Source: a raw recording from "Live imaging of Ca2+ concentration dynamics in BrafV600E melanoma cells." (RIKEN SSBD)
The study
Mouse BrafV600E melanoma cells expressing the calcium indicator GCaMP6s were implanted under the skin and imaged by two-photon microscopy in anaesthetised mice. Tumours were recorded before and after a Gq inhibitor (YM-254890), a calcium channel blocker (verapamil) or a tyrosine kinase inhibitor (dasatinib), to test which pathways drive calcium signals.

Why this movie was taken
It is one recording from that collection, of a parental tumour of unknown age in a skin flap. Drug status is uncertain: it is archived under YM-254890, but the file name suggests a baseline before dasatinib, and that the mouse moved or was moved. No injection time or paired recording is available. Green: GCaMP6s (brighter when cytosolic calcium rises; steady brightness may be expression level or autofluorescence). Blue: second-harmonic signal, mainly collagen, plus detector noise. Channel identities are inferred. Single plane, 930 nm excitation, 0.441 µm per pixel, 640 x 640 pixels; 15 frames, about 60 s apart, 0 to 842 s. Lightly smoothed, fixed contrast, no motion correction: movement can shift or distort the field, and cells can brighten or vanish by entering or leaving focus. Events under a minute may be missed or fill one frame.

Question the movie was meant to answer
Does GCaMP6s brightness change in individual tumour cells over these minutes, and if so where and when, as distinct from tissue movement or focus change?

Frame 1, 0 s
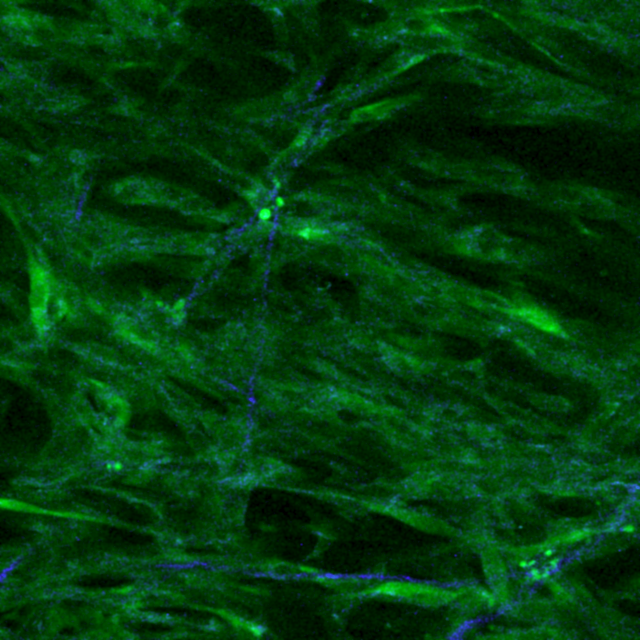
This tumour is a dense weave of elongated, spindle-shaped melanoma cells packed side by side in streams, with sparse collagen fibres, seen by second harmonic, threading between them and converging at a few nodes. BrafV600E keeps the MAPK pathway on without upstream input, but calcium remains open to outside control. In many cells, Gq-coupled receptors or tyrosine kinases activate phospholipase C, IP3 releases calcium from the ER, and plasma membrane channels admit more before pumps restore the low resting level. GCaMP6s brightens when cytosolic calcium rises and decays over seconds, so sampling each minute should catch sustained elevations but miss many brief spikes. The recording, probably a baseline, asks which cells change.

Most cells are dim now, consistent with low resting calcium, though weak expression would look the same. A few spindle cells stand out along their whole bodies, including the tapered one in the close-up and others beside the collagen strands; one frame cannot separate raised calcium from high indicator expression. The compact, very bright round bodies clustered at the collagen junctions are about 5 µm across or less, too small for whole macrophages; they are probably autofluorescent debris, cell fragments or granules inside stromal cells. Dark gaps may be vessels, unlabelled cells or matrix. The fibres and round bodies offer landmarks for judging tissue movement.

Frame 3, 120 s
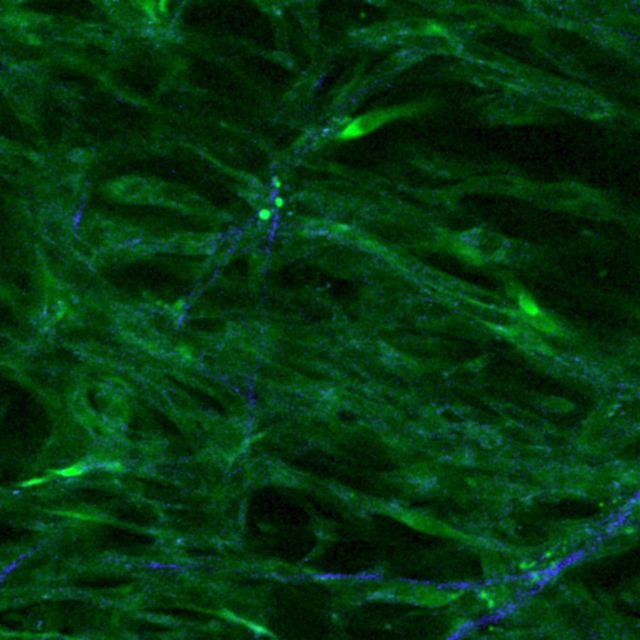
Individual melanoma cells are probably raising and clearing cytosolic calcium independently, each on a scale of about a minute. The spindle cell at the left edge, bright at the start, has faded, so its earlier brightness was not simply high indicator expression. A branched cell beside the central collagen junction flared through its body and processes at 60 s and was dim again by 120 s, while its neighbours did not light up together. The tapered cell along the upper strand is now much brighter at its collagen-side end, and a thin cell at lower left has just lit up.

The central round bodies hold position and brightness, so sideways movement cannot explain the central flare. The lower-right collagen and granules have changed appearance, however, and the vertical fibre has faded, so slight focus drift could contribute elsewhere. ER release through IP3 or channel entry could drive such pulses; the images cannot say which.

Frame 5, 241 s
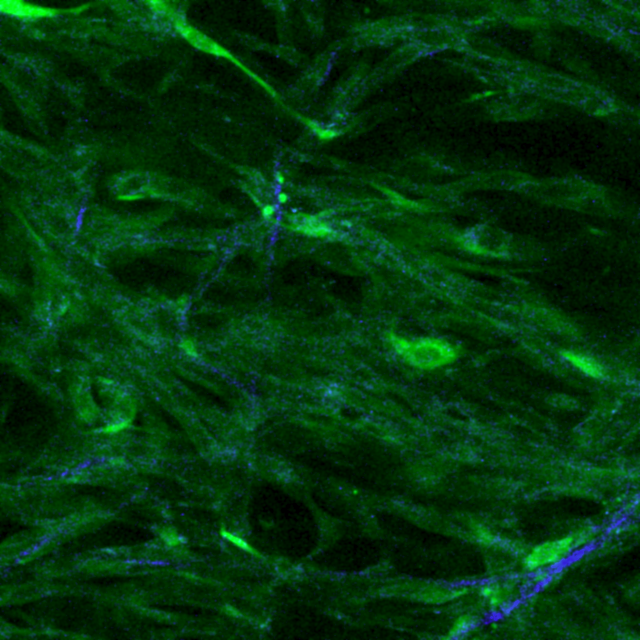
Calcium pulses probably keep appearing in different melanoma cells instead of spreading as a tumour-wide wave. By 180 s the tapered cell on the upper strand had gone dark, while several spindle cells beside the central junction, one below the centre, and two neighbours at lower left, one hugging a ring-shaped structure, were bright; all have since dimmed. Their shared timing could mean a common signal, such as a locally released ligand, or chance. Now a new set is bright: a long bipolar cell running to the upper strand, a spindle cell far along the central stream, and a rounder cell whose rim glows around a dimmer centre, probably the nucleus, from which GCaMP6s is often excluded.

The collagen pattern changed clearly from 120 to 180 s but little from 180 to 241 s, so the first step could owe something to focus, whereas the second is mostly calcium. Over that second minute the lower-left spindle cell and the one below the centre fall back almost to their surroundings, and the spindle cell just right of the junction fades within its outline, as expected when pumps clear calcium. The thin lower-left cell of 120 s is less certain, because a fibre now lies where it was.

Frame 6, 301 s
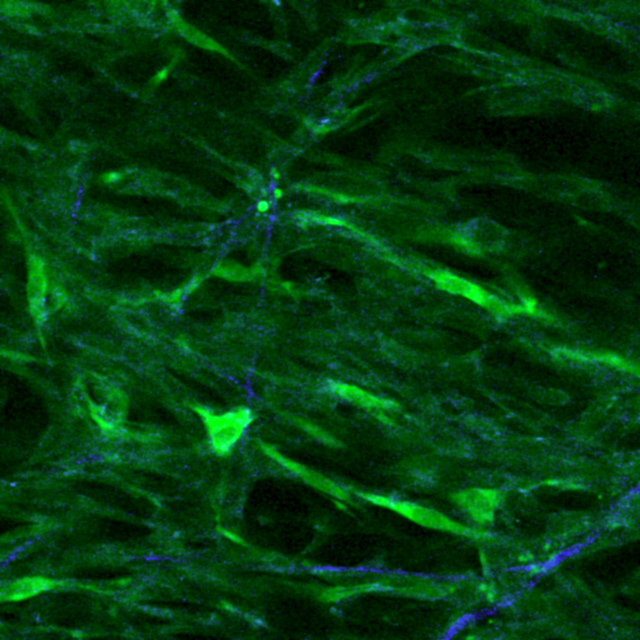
More melanoma cells have raised calcium together than at any earlier step, yet they remain scattered singles and small groups among dim neighbours. Around the dark gap below the centre, a triangular cell and two spindle cells lying end to end have brightened from near background within a minute. A cell with a long process has lit up along the stream leaving the central junction, touching a bright spot at its outer tip. Two earlier active cells are bright again in the same place and outline: the left-edge spindle cell of 0 s and, more weakly, the branched cell of 60 s. Repeated pulses in the same cell are therefore probable. Neighbouring active cells could share a local ligand or pass IP3 or calcium through gap junctions, but with no visible order of firing, coincidence remains possible.

The plane has moved since 241 s, back towards that of 0 to 120 s. The triangular cell was not visible in any of those earlier frames, so entry into focus is a poor explanation for it. The long bipolar cell has dimmed in place, as clearance would predict, but here the change of plane could contribute, as it could where the ring-like cell has vanished and near the lower-right collagen.

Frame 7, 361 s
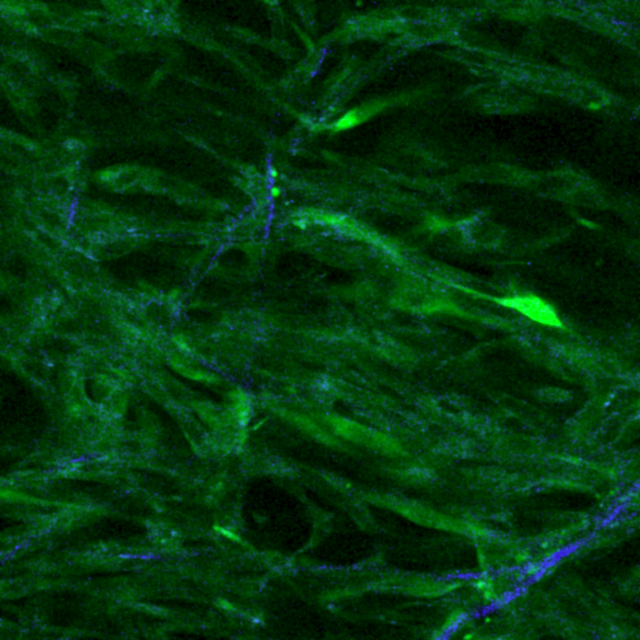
Raised calcium has probably subsided in several melanoma cells and shifted to others, but the plane also changed, so this is not clear evidence of a synchronous shutdown. The largest central round body has vanished while its smaller neighbours remain, the vertical collagen fibre survives mainly near the junction, the horizontal fibre beneath the dark gap has weakened, and a broader, differently shaped cell lies where the triangular one was. Loss of that cell, of the inner stream cell, and perhaps of those at the left edge and lower left, could therefore be loss of focus.

The right-hand spindle cell beside the dark gap dims but keeps its approximate position and outline, which fits calcium clearance better. Two cells now dominate. One is a tapered cell with a fine process at the far end of the central stream, where a spot was already bright at 301 s. The other, beside the upper strand, has the place and outline of the cell that was bright at 120 s and dark by 180 s, so it has probably fired again. Neither rise shows a wave spreading through adjacent cells; focus may exaggerate both.

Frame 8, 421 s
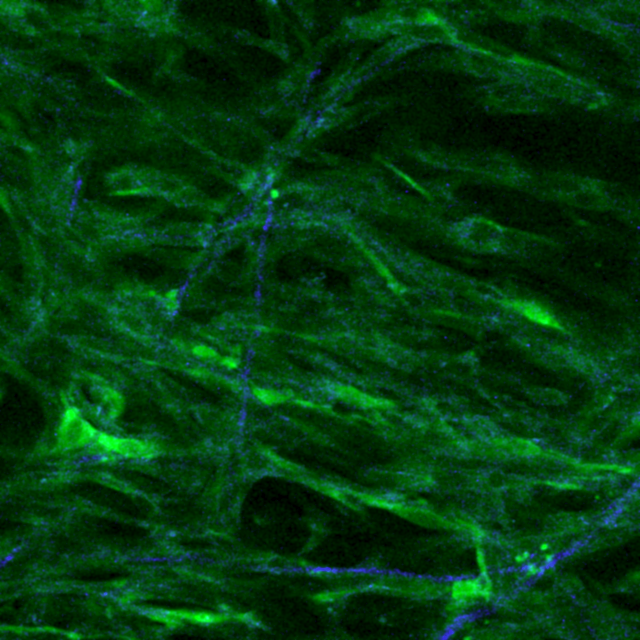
Calcium has probably risen in a touching pair of melanoma cells at lower left, beside a ring-shaped structure and short collagen segment that were already there a minute ago. The tissue has moved back to a plane close to that of 0 and 301 s: the vertical fibre again runs far down, the horizontal fibre beneath the dark gap has strengthened again, and granules reappear by the lower-right strand. No such pair was visible there in those earlier frames, so entry into focus is a weak explanation. Their dimmer oval centres fit nuclei that exclude GCaMP6s. A shared stimulus or junctional coupling could explain their pairing. A spindle cell below the centre is also bright again where it was at 180 and 301 s, and a square cell has lit up below the lower-right granules.

Other changes since the last minute are confounded by the returning plane, including loss of the broad cell left of the gap and the bright cell by the upper strand. The triangular cell bright at 301 s is absent although the landmarks match, so it has probably cleared its calcium since then. The tapered cell at the end of the central stream dims in place, as pumping calcium out would predict; its process is also lost, so focus probably contributes.

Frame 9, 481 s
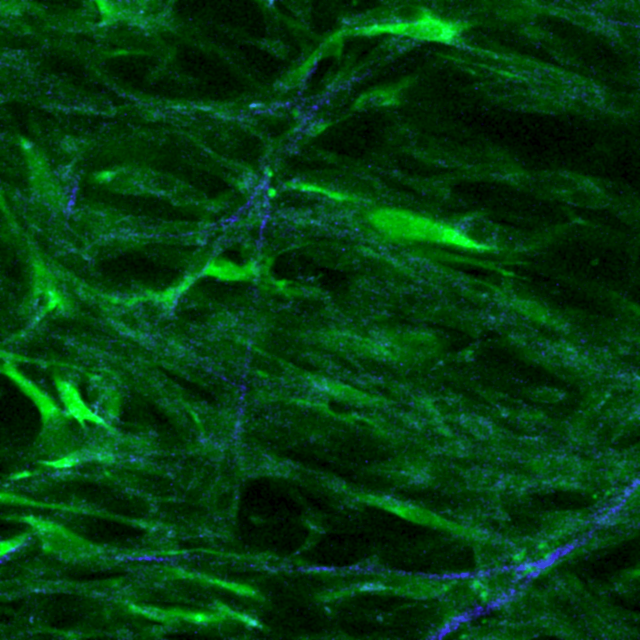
Calcium has probably risen in another scattered set of melanoma cells, mostly beside the collagen strands and at the left edge, while earlier active cells subside. The most convincing new signal fills a cell on the upper strand and its long process, where only a small bright patch was visible a minute ago; the adjacent collagen barely moved. The branched cell just below the junction is equally convincing. It fills the outline it had at 60 s and, more weakly, at 301 s, yet was dark a minute ago among similar fibres, so it has probably fired again. A large spindle cell right of the junction also glows throughout, but its outline was not recognisable before, so entry into focus could contribute. The tapered cell at the end of the central stream continues fading to a faint trace, consistent with calcium clearance.

At lower left, the touching pair has dimmed, and two other cells have lit up together: a spindle cell hugging the ring-shaped structure and its neighbour to the left. Both were bright together in the same places at 180 s and dim between, which suggests a recurrent pair sharing a stimulus or coupled by junctions, or chance. The dark gap and main fibres hold position, although local differences in collagen and granules show some focus change. No travelling wave is visible.

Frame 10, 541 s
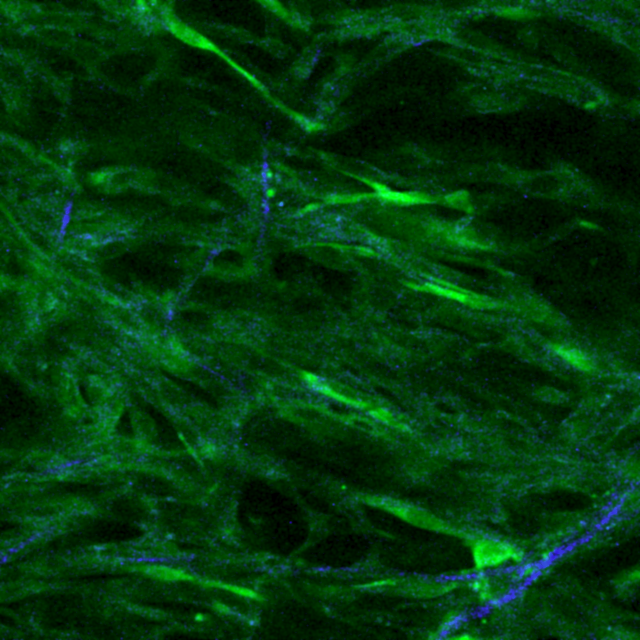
Calcium has probably risen in a new scattered set of melanoma cells while several of the last set cleared theirs. The best new case is an angular cell wedged against the lower-right collagen strand. It brightened strongly while the spindle cell touching it kept its outline and brightness and the strand stayed put, so that neighbour was not obviously recruited. A spindle cell below the centre also brightens roughly where a dimmer outline lay.

The long bipolar cell running to the upper strand is bright again, with the same body and process as at 241 s. The plane has shifted in the last minute, with the oblique collagen by the junction fading, but it now resembles that of 180 s, when this cell was dim. Repeated firing is therefore more likely than focus alone. A branched spindle cell right of the junction likewise lies where one was bright at 180 s, and a cell far along the central stream lies where one was bright at 241 s.

The large spindle cell right of the junction has faded to a patch beside a landmark still in place at its tip, and the branched cell just below the junction leaves a dim band under the same dark oval. Both fit calcium clearance, though the plane shift may contribute. The losses at lower left and on the upper strand are ambiguous.

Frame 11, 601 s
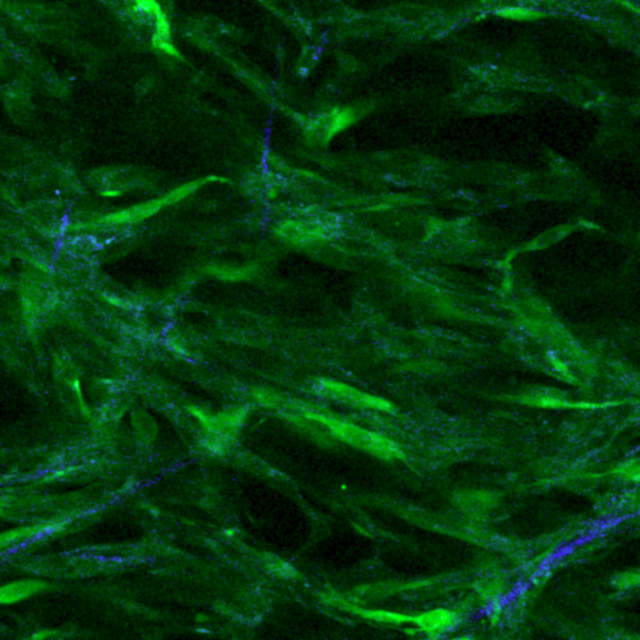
Most of this turnover probably reflects a new tissue plane rather than calcium switching. A long collagen fibre has appeared at lower left, the horizontal fibre beneath the dark gap is gone, the lower-right strand has changed course, and the small round bodies at the junction have largely faded. The dark gap and a tiny bright spot above it barely moved, suggesting mainly a change in depth. The parallel spindle cells below the centre, the angular cell beside the gap and the bright cell at the bottom could therefore simply have come into focus; losing the angular cell at the lower-right strand does not show clearance.

The better candidate for a calcium rise is the spindle cell at upper right, brightening over a dim outline already there. Conversely, the long bipolar cell at upper left and the spindle cell beside the gap leave faint bands along their former paths, as pumping calcium out would predict, though defocus could do the same. No travelling wave is evident.

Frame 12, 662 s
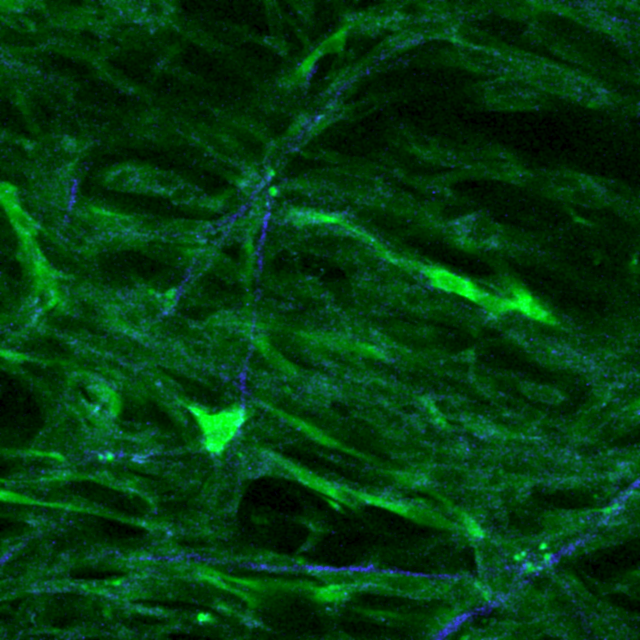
The tumour has returned to a depth close to that at 301 and 421 s, which makes several calcium rises more credible. The long vertical fibre, the horizontal fibre beneath the dark gap, the ring-shaped structure, the junction's smaller round bodies and the lower-right granules are all back, so the tissue probably moves reversibly in depth.

The triangular cell left of the gap is the best case: it keeps its place and much of its outline from 601 s but now glows throughout. It was equally bright in this place at 301 s, yet invisible at 421 s among similar landmarks, so it has probably fired twice and focus alone is a poor explanation. Two cells end to end along the central stream are also bright, one trailing a fine process toward the junction. They occupy the same places as at 301 s, and the inner one was dark at 421 s, so it too has probably fired again. The outer one includes the site of the tapered cell of 361 s. Their pairing fits coupling or a shared ligand; chance remains possible. A long cell at the left edge is also brighter than at 421 s.

The losses of the parallel spindle cells and upper cells mostly follow the plane change and do not show clearance.

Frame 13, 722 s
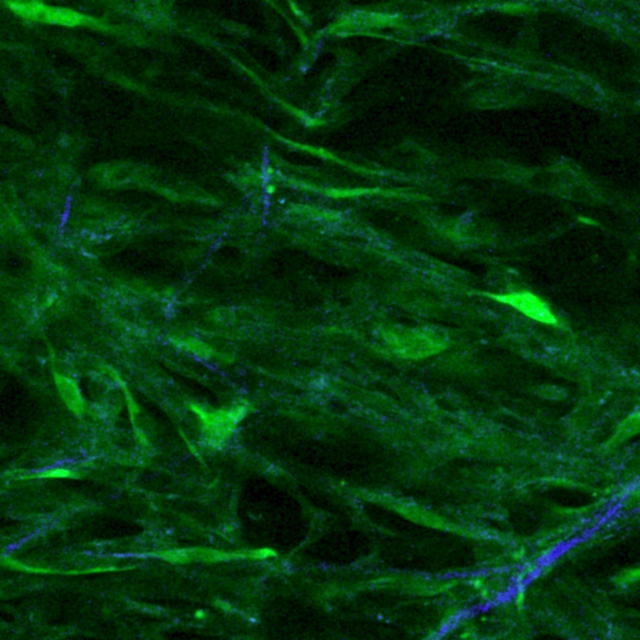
The triangular melanoma cell left of the dark gap and the outer cell of the central-stream pair probably still have raised calcium. The plane has moved to one close to that of 541 s: the upper strand has broken up, the vertical fibre survives only near the junction, and the lower-right strand is thicker. At 541 s neither site held a bright cell, so both signals exceed their best-matched baseline. The triangular cell is dimmer than at 662 s but brighter than at 601 s, and keeps its three-cornered outline. Pumps may have begun to return calcium to the ER or out of the cell, but the plane change alone could explain this dimming.

The stream pair's inner partner and its fine process have faded into a dim band while the outer cell stays bright. If that is clearance, the cells are not locked together, which weakens strong coupling, but the partner may simply lie outside the plane.

The broad oval cell right of centre has the place and outline of the ring-like cell of 241 s and was dim at 541 s, so it has probably fired again. The spindle cell beside the faint ring-shaped structure, bright at 180 and 481 s, is also moderately bright. The slender cells above the junction may have come into focus. No wave connects them.

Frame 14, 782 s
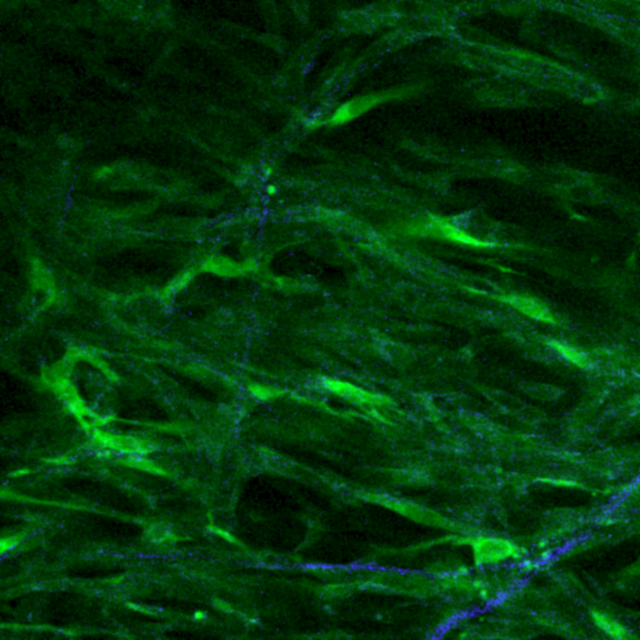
The triangular cell and inner stream cell have probably cleared the calcium they held at 662 s. The plane has moved back towards that of 662 s, and the collagen around them is similar, yet neither is visible. The outer stream cell also dims markedly in its tapered outline, below its 662 s level, while the spindle cell right of the dark gap holds its shape and brightness. Pumps lowering cytosolic calcium would produce this, with some help from the plane shift.

Other cells have risen. The branched cell below the junction again fills the outline seen at 60, 301 and 481 s, but was dark at 0, 421 and 662 s among similar fibres, so repeated calcium pulses explain it better than focus. The spindle cell below the centre, bright at 180 and 301 s, also returns. The cell just beyond the outer stream cell lies where one was bright at 241 and 541 s, so it need not have been triggered by its neighbour now. The rounded cell at the lower-right strand has the place and similar outline of the angular one of 541 s. Upstream, a dim patch beside collagen becomes a bright spindle body.

At lower left, bright cells curve around the ring-shaped structure, perhaps a small vessel or unlabelled cell; the one beneath it resembles one of the 421 s pair.

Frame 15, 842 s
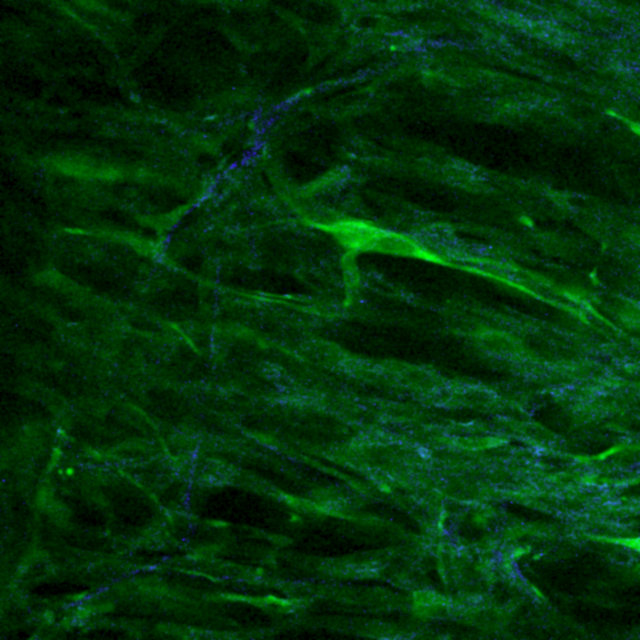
The tumour has moved too far, both sideways and in depth, for this last interval to show calcium changes in individual melanoma cells. The tissue has slid by nearly 20 µm, mainly leftward. The thick lower-right collagen strand is gone, and the vertical fibre and probably the dark gap lie further left. The strong oblique fibre at the upper left is probably the old strand through the junction, seen at a different depth. Muscle activity, breathing or drift of the skin flap could be responsible.

The large branched cell right of the junction probably came into view through that movement: a melanoma cell is unlikely to build such a long process and a side branch within a minute. Once the slide is allowed for, it overlaps the place of the large spindle cell of 481 s and of the bright spindle body of 782 s, so it may be the same cell cut at another depth, but identity is unproven. Its dimmer oval fits a nucleus excluding GCaMP6s. Its bright cytoplasm may mean raised calcium or strong expression, and no comparable view supplies its baseline. The previous bright cells likewise cannot be said to have cleared calcium.

Across the recording, asynchronous minute-scale pulses in scattered cells remain probable, best supported where cells kept their outlines among stable landmarks; no tumour-wide wave was seen.

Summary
BrafV600E melanoma cells form streams of spindle cells threaded with collagen. Some probably raise cytosolic calcium through ER release or channel entry and clear it with pumps, although this movie identifies neither route.

Scattered cells brightened asynchronously on a scale of a minute or more, most extensively at 301 and 481 s, and several did so repeatedly in the same outline. The branched cell below the junction was bright at 60 and 481 s and moderately so at 301 and 782 s. The triangular cell and both central-stream cells were bright at 301 and 662 s, two lower-left neighbours at 180 and 481 s, and the long bipolar cell at 241 and 541 s. By 782 s the triangular and inner stream cells had gone and the outer one had dimmed.

The tissue moved back and forth in depth. One family of planes recurs at 0–120, 301, 421–481, 662 and roughly 782 s; others at 180–241, 361, 541 and 722 s are similar to one another. The 601 s plane is more extreme, and large movement at 842 s prevents comparison. Changes between families are ambiguous; changes within one are mostly calcium. No travelling wave was seen, but one frame a minute could miss one.

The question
Yes for a minority of cells. GCaMP6s brightness very probably changes where landmarks match. The triangular cell is absent at 0, 421 and 481 s but bright at 301 and 662 s. The branched cell is dark at 0, 120, 421 and 662 s but bright at 60 and 481 s, so its signal is a series of pulses and not one long rise. The lower-left spindle cell falls back between 180 and 241 s with the collagen nearly unchanged, then lights again at 481 s in the other plane family. The spindle cell right of the dark gap stays recognisable at 0, 301, 481 and 662 s, brightest at 301 s. Many other appearances and losses remain ambiguous. With one plane, minute sampling and uncertain drug status, the movie cannot give exact onset, pulse frequency, source or drug effect.

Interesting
1. The triangular cell and stream pair, roughly 120–140 µm apart, are bright together at 301 and 662 s but not at 481 s. The two lower-left neighbours are likewise bright together at 180 and 481 s. They could be recurrent groups responding to a shared ligand, or coincide by chance. Good confidence in repetition, low in coordination. Fast, motion-corrected volumes with a calcium-insensitive red marker would test both.

2. The outer stream cell is bright at 0 and 421 s while its partner is dim, yet both are bright at 301 and 662 s. Contact may couple them only intermittently, or they may share a stimulus. Low to moderate confidence. Uncaging IP3 in one cell, with and without gap-junction block, would test this.

3. The largest round body, about 5 µm across, is present at 301 s, disappears by 361 s and is still absent at 662 s, although smaller neighbours remain visible and the plane returns. It may have moved, been engulfed, or left the plane. Low confidence. Z-stacks with macrophage and cell-death labels, plus spectral imaging for autofluorescence, would distinguish these.

